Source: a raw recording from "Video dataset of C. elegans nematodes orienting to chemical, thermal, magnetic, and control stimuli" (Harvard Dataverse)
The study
The authors filmed groups of wild-type adult C. elegans in chemical, thermal or magnetic gradients and in matching controls, tracking animal centroids to compare migration strategies.

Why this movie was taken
It is one of many assays, one movie each, and serves as a control for the chemotaxis and thermotaxis assays. Nominally 20-30 N2 day-1 adults were placed together in a droplet at the centre of a 10 cm square of agar, with no applied gradient. Worms can crawl away only once the droplet is absorbed; that time is not recorded. Single low-magnification greyscale view, no fluorescent marker: worms are small bright curves and merge when clumped. Only the central ~36 mm is seen (roughly 56 µm/pixel, inferred), so worms may leave or re-enter. 360 frames, 5 s apart, 0 to 29 min 55 s (inferred; no printed clock). Body undulations are not resolved. Background subtraction and dimming of static features also dim worms that stay put and leave dark halos around clumps. Fixed lines, scratches and dark marks are taken to be plate features, reflections or pen marks of unknown meaning.

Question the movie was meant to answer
How do worms released together move across the agar over time when no stimulus is applied, and is there any directional preference?

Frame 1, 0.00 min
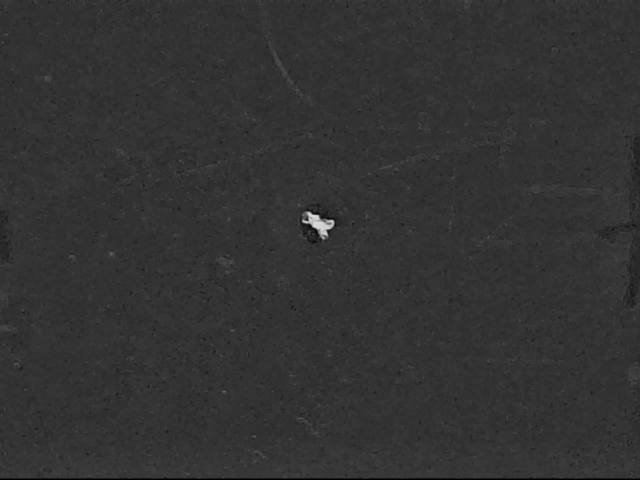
The system is a group of adult *C. elegans*, each about 1 mm long, whose nervous system of 302 neurons steers a simple crawling body. Motor neurons contract the dorsal and ventral body-wall muscles alternately, sending bends along the animal, and the thin water film presses it onto the agar so those bends give thrust. Sensory neurons, including AWC, ASE and AFD, feed interneurons such as AIY, AIB and AVA, which set how often a worm runs, reverses or makes a sharp turn. In other work, worms removed from food turn often and search locally for roughly 15 minutes, then make longer runs and disperse. With no gradient applied, this control asks how the animals spread by their own motor programme, and whether their headings favour any side.

At the start, the worms are still gathered at the release point, in one tangle roughly 2 mm across, and none is clearly crawling elsewhere. Curved bodies loop out from its margin, but overlap prevents a count. Surface tension of the remaining droplet probably holds them together, since a swimming worm cannot easily break through the liquid's edge; mutual contact could also contribute. A single frame cannot show whether they are thrashing.

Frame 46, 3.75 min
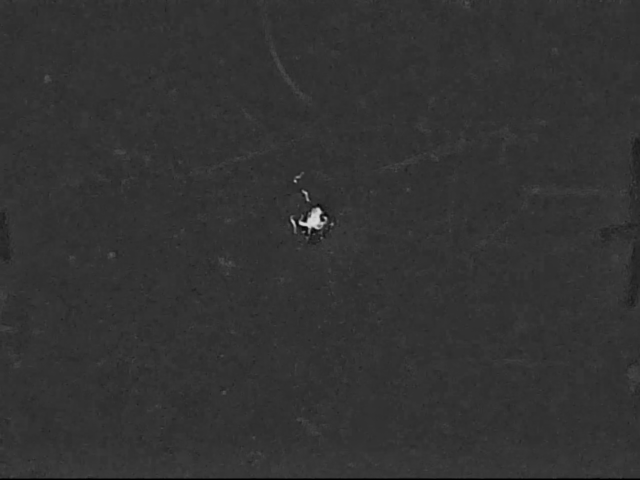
Individual worms are beginning to stray from the release point, though none has yet gone far, probably as agar absorbs the droplet and capillary forces weaken. For about two minutes the tangle keeps changing shape without dispersing, so the animals are active but confined; one body briefly parts from it near 1.50 min but is held again at once, consistent with a liquid edge or entangled neighbours. The first lasting separation comes by 2.08 min. Now three worms lie clear of the clump, while other bodies project from its margin.

The first escapee crawls outward at roughly 0.1 mm/s, reaches about 3.5 mm near 2.83 min, then turns back and shuttles around 2.8 mm for the rest of the interval. Free-crawling adults elsewhere cover roughly 0.1–0.2 mm/s, so frequent reversals and turns, as in local search, or residual liquid could explain its small net displacement. Three worms cannot establish a directional preference; where the droplet first gave way may have set their exits.

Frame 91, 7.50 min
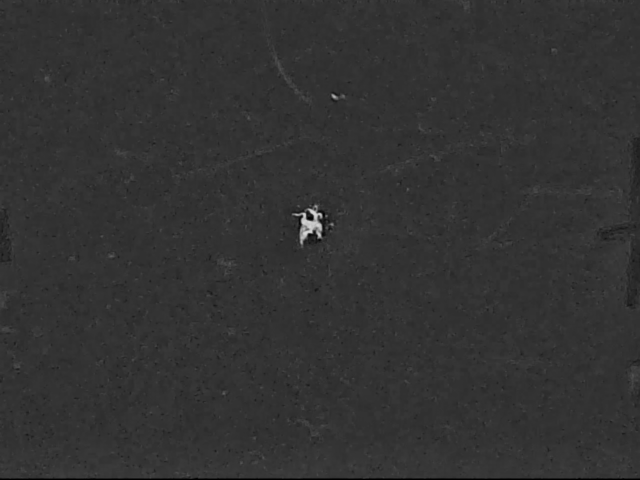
The release is stalling: most worms stay in the tangle, and only one is clearly exploring the agar. Two of the three earlier escapees are no longer separate by 4.00 min, far too soon to have crossed the field, so they most likely rejoined the clump, and later bodies that poke out, as near 4.42 min, are drawn back too. Residual liquid probably recaptures worms near the edge. Social attraction is less likely, since N2's NPR-1 receptor variant suppresses aggregation (PMC6522220). The clump still reshapes and opens gaps as bodies reach out, so its members remain active.

The lone worm, followed every 5 s as one animal, keeps up about 0.08–0.09 mm/s for most of the interval. It heads out and curves round to about 6 mm, turns back near 5.6 min to within 4 mm of the clump by 6.1 min, then leaves again, ending about 7 mm away. It crawls nearly 20 mm for about 5 mm of net displacement, as expected of local search, in which AIB and AVA promote reversals and reorientations. One wandering animal reveals no group preference.

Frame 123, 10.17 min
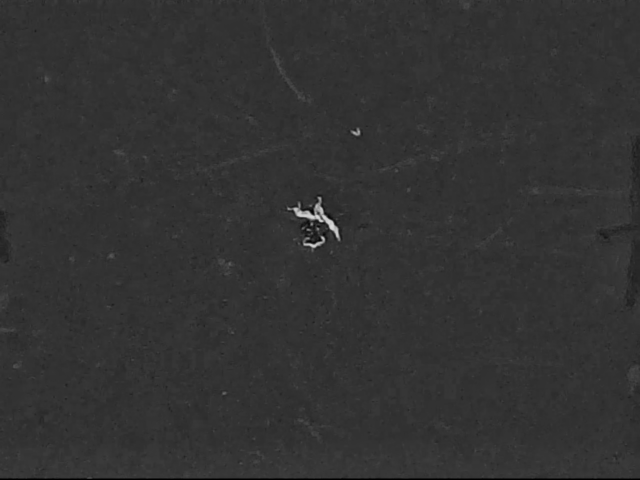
The clump is loosening into crawling strands, though no new worm has clearly got away. Its compact mass opens gradually from about 2.4 mm to about 3 mm across, first into two leg-like bundles by about 8 min and then into separate strands after about 9 min, and ends as thick bundles with a curved strand detached behind them. The bundles are too wide for one adult, so several worms probably lie side by side. Shared water films could zip their wet bodies together even as the main droplet drains, a likelier explanation than social attraction in N2. Static-signal dimming could hide quiet worms between the strands.

The lone worm runs outward at about 0.08 mm/s to between 10 and 11 mm from the clump, slows near 8.42–8.83 min, at times in a hooked posture, then heads back to between 5 and 6 mm, where it slows again and folds into a hook by 10.17 min. Such pauses are consistent with reversals or deep omega turns, in which RIV and SMD neurons drive the bend in other work. This second return fits local search; with no applied gradient, chance reorientation is a sufficient explanation.

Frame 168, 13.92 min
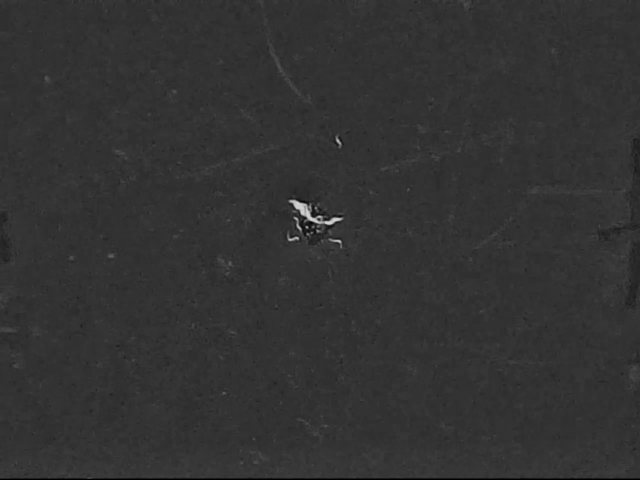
The group is separating into individual bodies but still not dispersing. The strands stretch to about 4 mm near 11.00 min, draw in again, then rearrange; so 10.17 min was not a steady loosening, and the group stays about 3–4 mm across. Its members keep bending and changing neighbours, so the failure is probably in getting free rather than in moving. One slim worm gets about 3 mm out by 13.58 min, but none is that far at 13.92 min, when three slim bodies, each about one adult long, lie close beside a bundle too thick for one worm. Thinning water films probably let bodies peel apart yet still pull them together on contact. Earlier strays were lost again, so these three need not be lasting escapees.

The lone worm repeats its loop: it runs out at about 0.07 mm/s, turns near 11 mm, pauses 8–9 mm out from about 12.4 to 13.1 min, then returns to within 5 mm. It travels about 14–15 mm for about 1 mm of net displacement. This third approach still fits local search, though residual cues at the release site could also bring it back; one worm cannot distinguish them.

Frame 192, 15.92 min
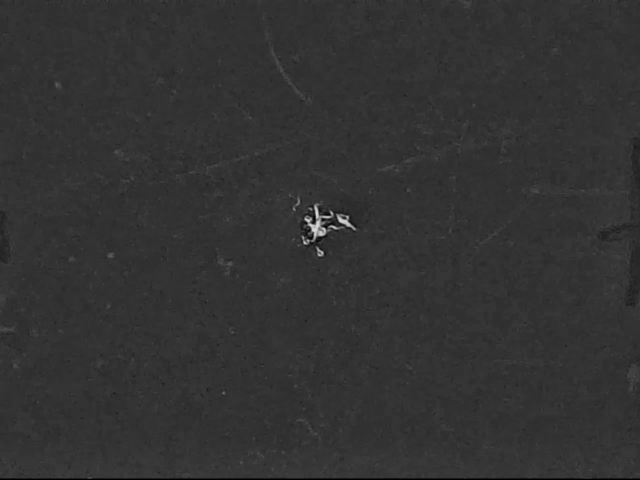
The lone explorer ends its excursion by rejoining the group, leaving no worm out on the open agar. It runs almost straight in at roughly 0.07–0.08 mm/s and is no longer separable by 14.92 min. A direct approach fits a chance run or a response to cues from its neighbours or the release site; one return cannot decide. The three slim bodies proved temporary, having merged with the group by 14.58 min.

The thick bundle breaks into several smaller groups by 14.92 min, and one remains apart at the side with a gap between its bodies, so side-by-side adhesion is probably weakening. Yet the cluster still spans only about 3–4 mm. A worm that separates by 14.92 min is lost again by 15.25 min. Now one slim worm lies at the edge, and another body beside the clump has closed into a loop. This posture suits an omega turn, which would redirect a worm without carrying it far, though two touching worms could look alike. The group shows no outward bias.

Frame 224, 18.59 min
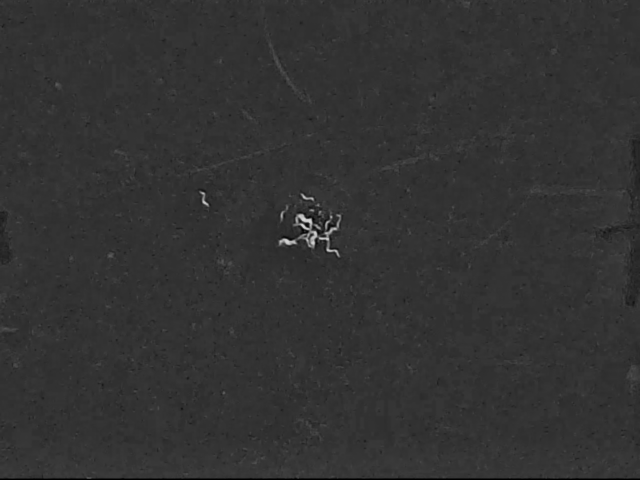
The group is coming apart into single crawlers, but most still stay at the release point. Around 16.84 min bodies radiate on nearly all sides, then draw back by 17.25 min before spreading again to about 4 mm. Much of the thick bundle has now resolved into slim bodies, several with the S-shaped bends of crawling, as expected if the liquid that bound them is draining. Contacts persist, so the remaining film probably still links neighbours.

One worm has broken clear. It leaves near 17.92 min and reaches about 5 mm by 18.17 min, where it slows and hooks, probably reversing or turning; it then runs past the group's flank and is about 6.5 mm away on a different bearing at 18.59 min. After the hook it covers about 6 mm in 25 s, 0.24 mm/s, roughly three times the earlier explorer's pace. A second worm strays about 2 mm beyond the opposite margin for some 25 s and then is lost among the group again. Brisk travel supports release, rather than weak locomotion, as the limit on dispersal. The radiating bodies favour no side.

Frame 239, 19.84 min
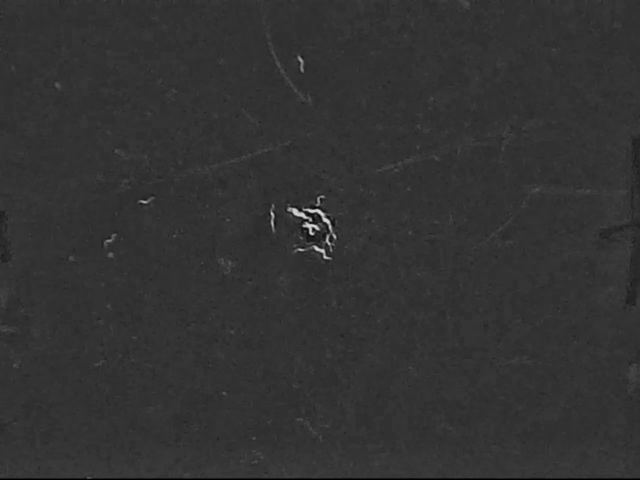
The group has begun to disperse: three worms are now crawling on open agar at once, more than at any time since the brief early escapes. The first keeps up about 0.21–0.26 mm/s until 19.17 min. It then slows sharply for about 25 s at 13–14 mm from the group, probably reversing or turning, and is now heading partly back. Two others, just outside the group at 19.42 min, run nearly straight on different bearings at about 0.25–0.28 mm/s, ending 9–10 mm out.

These runs are about three times faster than the earlier explorer's. A thinning film probably now gives better release and grip. A shift from local search to long runs, as reported elsewhere after about 15 minutes off food, could contribute, although only about half of individually tracked worms show such a clear switch (PMC12310198), and the timings overlap.

Most worms stay within about 3–4 mm, rearranging, with slim bodies standing apart beside them. The recent exits favour one side, but three worms that may share a gap in the liquid's edge cannot show a preference.

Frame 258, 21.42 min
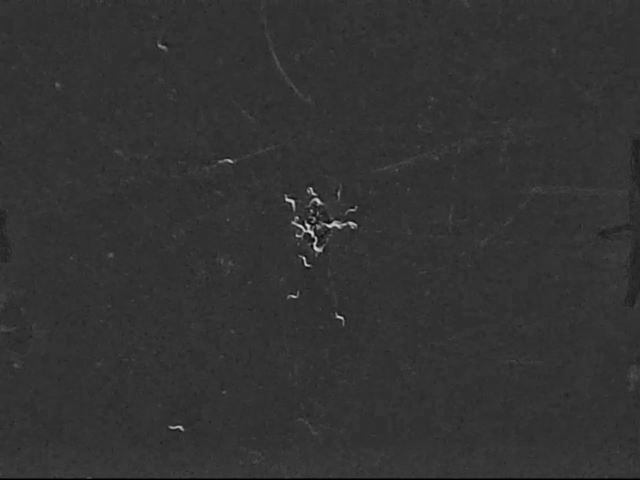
Release is now becoming more general: two more worms clear the group and a third lies just outside it, so with the three earlier runners at least five are on open agar. The newcomers emerge opposite most of the earlier exits, one outside the group by 20.92 min, and now lie about 4–6 mm out. This weakens the idea of a single gap or a shared heading. The remaining group spreads into slim bodies radiating over about 4 mm, which fits films thinning around its whole edge, though thick contacts persist.

The runners mostly hold 0.2–0.28 mm/s but do not simply head outward. One sweeps a broad arc around the group, staying about 13–17 mm away; a slight dorsal–ventral bias in its bends could curve a long run without a gradient. The other two pass close together, blurring their identities. One now runs back to within about 6 mm, while the other barely advances, probably reversing or turning. Fast travel thus still includes reorientation, with no common direction.

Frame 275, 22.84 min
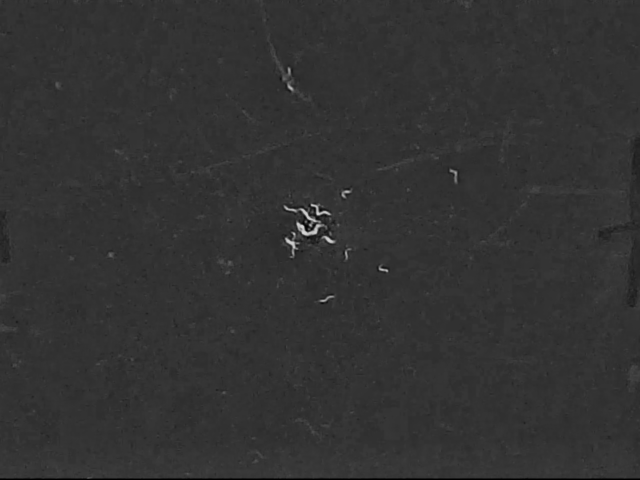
More worms are getting free, but they are not getting farther away: about seven now lie clear of the group, up from five, yet none is beyond about 9 mm, whereas the farthest was about 14 mm away. Escape and dispersal are therefore separate steps. That farthest animal slows near 21.67–21.92 min, probably to reverse or turn, then runs inward and probably comes within 2–3 mm of the release point by 22.84 min.

Three other runners, at about 0.2–0.28 mm/s, curve round the group: one loops round one flank in one sense and ends at the group's edge, while two go round in the opposite sense, one wide and one closer in. Individual bias is a likely cause, because worms crawl on their sides: the same ventral bias curves the path clockwise or anticlockwise depending on which side is down. Attraction to the release site remains possible.

Two worms meet about 8 mm out by 22.34 min, separate, then touch again; chance or a shared film would suffice. A thick bundle still persists at the release point, and headings show no common direction.

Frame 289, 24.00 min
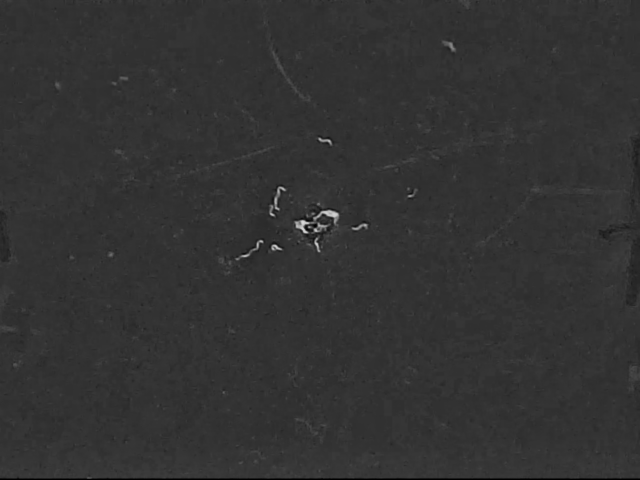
Escape and outward travel now occur together: about ten worms lie clear of the group, up from seven, and two exceed 12 mm. Of the pair that met earlier, one stays near the meeting place until about 23.42 min, then leaves at about 0.23–0.26 mm/s, ending faintly visible 13–14 mm out. Another runs outward at about 0.2 mm/s, turns or reverses near 12 mm and doubles back. A third, if one worm, curls tightly by 23.59 min, then resumes at about 0.27 mm/s, as expected of an omega turn between runs. Long runs thus alternate with reorientation, so the lull at 22.84 min was temporary.

Several worms now leave from the side with fewest recent exits, and two crawl outward nearly end to end, perhaps sharing a film or a path. This further weakens any common heading. The remaining group repeatedly spreads and contracts, finishing as thick bundles around a gap, so capillary adhesion probably still recaptures neighbours.

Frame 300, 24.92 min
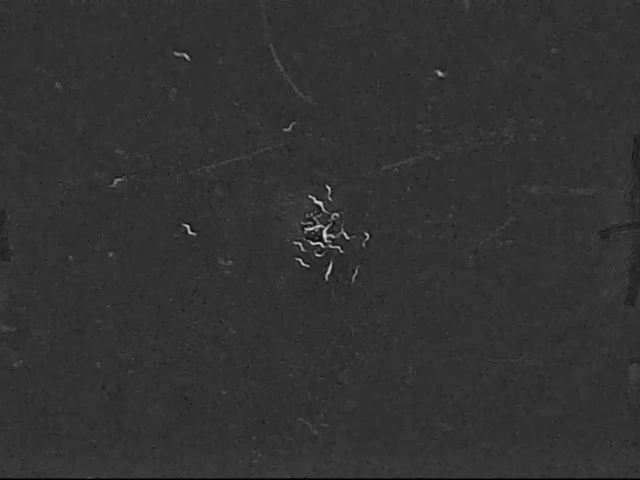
The remaining bundle is resolving into individual crawlers: by 24.92 min most of it is slim, S-bent bodies, many separated by bare agar, across about 5 mm. The thick bundles around a gap at 24.00 min have nearly gone, so the films joining neighbours are probably failing, although a few contacts and a tight coil, perhaps an omega turn, remain.

Separation still does not commit worms to dispersal. Several that stood clear around 24.50–24.59 min crawl back to the group's edge, too far out for capillarity to pull them; reorientation or release-site cues are likelier. The faint outermost worm reaches about 17 mm, turns and is back near 12 mm. Another runs from 12 to 6 mm at 0.22 mm/s, a third arcs around the group, and two head outward to 11–12 mm.

All five distant worms occupy one half of the field, but their headings differ and others now emerge opposite, so this is not yet a preference.

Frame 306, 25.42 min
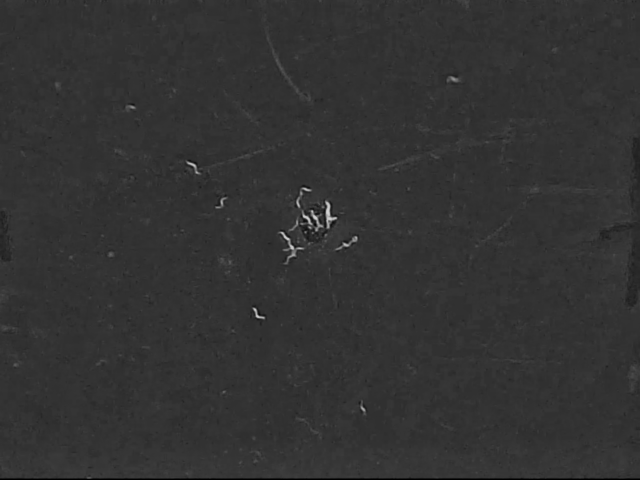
The group keeps shedding free crawlers while those remaining re-form contacts. A worm from its margin runs almost straight for about 7.5 mm at 0.25 mm/s, ending 10 mm out in the half that held no distant worms at 24.92 min, so that one-sidedness was not a shared heading.

The other runners mostly redirect rather than disperse. Two circle the group in the same sense at about 0.2 mm/s, 5–7 mm out. Ventral bias with similar body sides down could explain this, as could release-site cues. Two more touch near 25.25 min and part within seconds, one outward and one inward; smooth crossing paths fit, so neither need have reversed. Another stalls 11–12 mm out, hooks, then moves slowly back, probably a reversal or turn.

Around 25.25 min many slim bodies ring the release point, some curved along its rim, perhaps guided by a residual wet edge. By 25.42 min several touch again in chains and crossings, so the failure of films inferred at 24.92 min is incomplete, though chance encounters could contribute.

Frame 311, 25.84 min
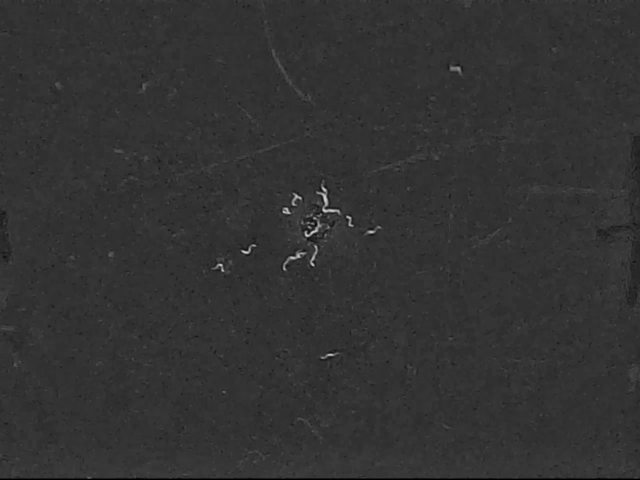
The release point is emptying, but the worms around it linger instead of dispersing. Mostly one curved body remains clear at the centre, though background subtraction could hide quiet animals. Most of the rest stand 1–3 mm out, singly or in small touching groups. One touching pair on the rim separates by 25.67 min, while others meet or curl, including a tight loop that may be an omega turn, so residual films now probably hold few neighbours at a time.

Farther out, one worm keeps a straight run of about 0.23 mm/s and leaves the field by 25.75 min, about 14 mm from the group. Two others, 11–13 mm out on different bearings, move away and then double back, probably reversing or turning. Three curve round the group in the same sense at roughly 0.15–0.26 mm/s, one bending inward to about 4 mm. Shared body side could explain this curvature, but three agreeing makes a release-site cue worth keeping in mind. Headings still show no common direction.

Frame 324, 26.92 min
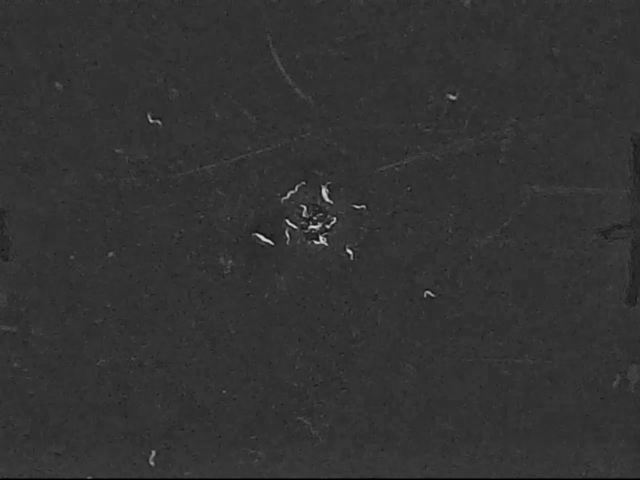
The worms that had spread from the release point mostly come back and then separate again, so the emptying at 25.84 min was a temporary swing. By 26.34 min nearly all are in a connected mesh about 3 mm across. Bodies then radiate outward, some briefly joined in a closed loop, and by 26.92 min most are separate, with a few thick or crossed pairs left. Inward crawling probably brings neighbours into contact, and remaining films may briefly hold them.

Only one nearby worm clearly disperses. Two of the earlier circlers touch near 26.00 min; one then runs outward at about 0.25 mm/s while the other rejoins the group, and the runner slows about 16 mm out. One worm shuttles 10–12 mm away with little net gain, as repeated reversals would produce, while another ranges to about 15 mm before running back to 11 mm. A third arcs to just under 9 mm, then doubles back. A worm enters at the field edge by 26.50 min and crosses a corner at about 0.25 mm/s, holding about 19 mm from the group; it may be the runner that left the field at 25.75 min. Headings still share no direction.

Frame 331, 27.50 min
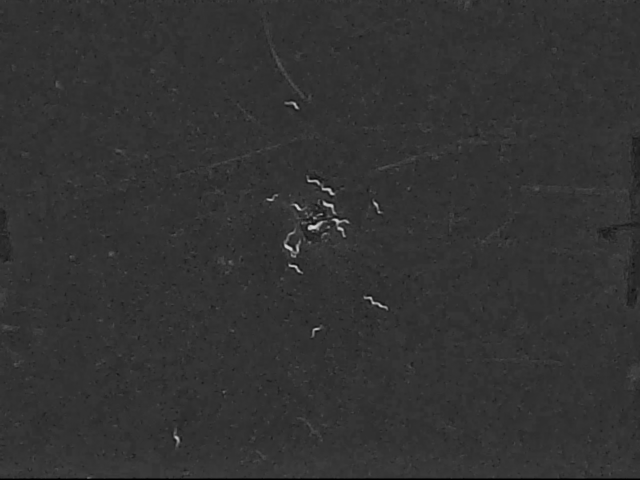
The distant worms turn inward, so the group gains little ground although most of these animals crawl at full pace. One runs almost 9 mm at about 0.25 mm/s, from 10–11 mm to within 4 mm of the group. Another arcs in at a similar pace, to about 7 mm. Direct homing is not the whole explanation: the first worm finally bends past the group's side, while a third, at about 0.2 mm/s, comes within about 5 mm and veers away. Curved runs with reorientations suffice. The corner-crossing worm leaves the field by 27.17 min. The farthest of the rest bends tightly, leaves by 27.34 min and probably returns by 27.42 min, reaching about 14 mm.

From the group only one small body clearly moves out, slowly, to 5–6 mm. It looks thicker than a single worm on the way and is nearly twice one adult's length by 27.50 min, so it is probably two worms travelling in contact, perhaps bound by a shared film. The third worm passes close to it near 27.34 min without lingering, so neighbours need not attract or hold one another on open agar.

Within the group, one thick bundle resolves into two slim bodies lying nearly end to end, while others form a loop. Contacts there still break and re-form, and headings share no direction.

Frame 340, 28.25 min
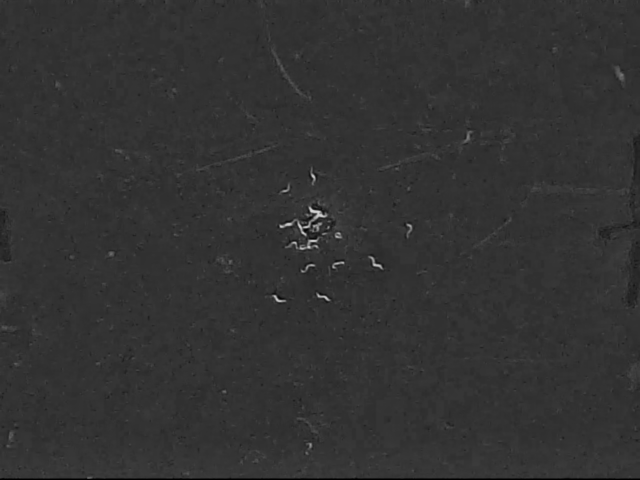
The group now spans a wider range of distances, because its worms switch between long runs and reorientation independently of one another. One animal keeps up about 0.26 mm/s and reaches roughly 21 mm, the farthest yet, bending as it nears the field edge. Another comes within about 5 mm, curves past and leaves again to 10 mm at a similar pace, which again argues against simple homing. Two more reverse or turn after outward runs, one near 7 mm and one near 13 mm. A faint worm at another edge has probably re-entered.

The long body about 5 mm out barely advances and resolves into two worms by 28.00 min, which confirms that it was a pair in contact. Contact can therefore persist for some tens of seconds on open agar and may slow the worms it joins, since both crawl off once apart. A pair nearer the group parts within 5 s.

At the release point, bodies spread into a ring by 27.84 min, then re-form crossing chains, with one tight coil beside them, perhaps an omega turn. Films and encounters probably still link neighbours. Headings remain mixed.

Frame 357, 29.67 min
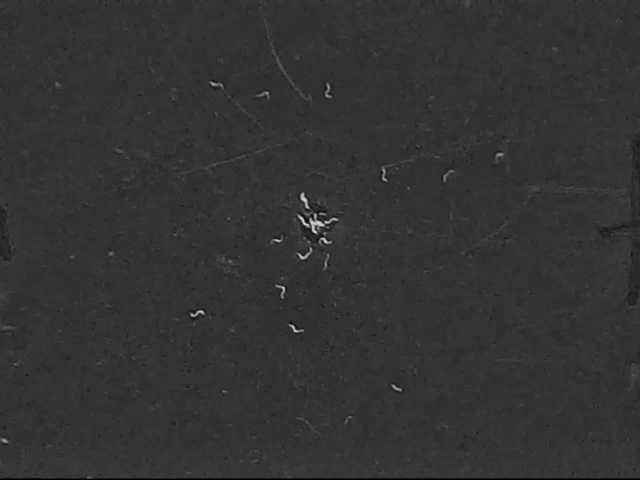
The group is now dispersing on balance: worms more than about 6 mm from the release point rise from about four to nine, drawn from animals that had lingered nearby. They occupy most bearings, as expected if each worm reorients independently with no gradient to align them.

Runs are long but curved. One animal sweeps a broad arc out to about 11 mm at roughly 0.2–0.25 mm/s, and another redirects more sharply near 29.17 min. The worm first about 19 mm out probably curves along the field edge at 0.2–0.25 mm/s and ends within 7–8 mm, so spread still includes returns. Another enters at an edge by 29.08 min and heads outward to a corner, about 21 mm away.

A thick body that leaves the group near 28.75 min is two worms in contact: they crawl slowly out to about 4–5 mm, part by 29.33 min, touch again at 29.42 min with one curled against the other, and are separate within another 10 s. Paired travel thus recurs on open agar, probably through a film shared at departure. About 3 mm of thick, crossing bodies remains at the release point, so contacts, perhaps through residual films, still detain a minority while most of the rest roam freely.

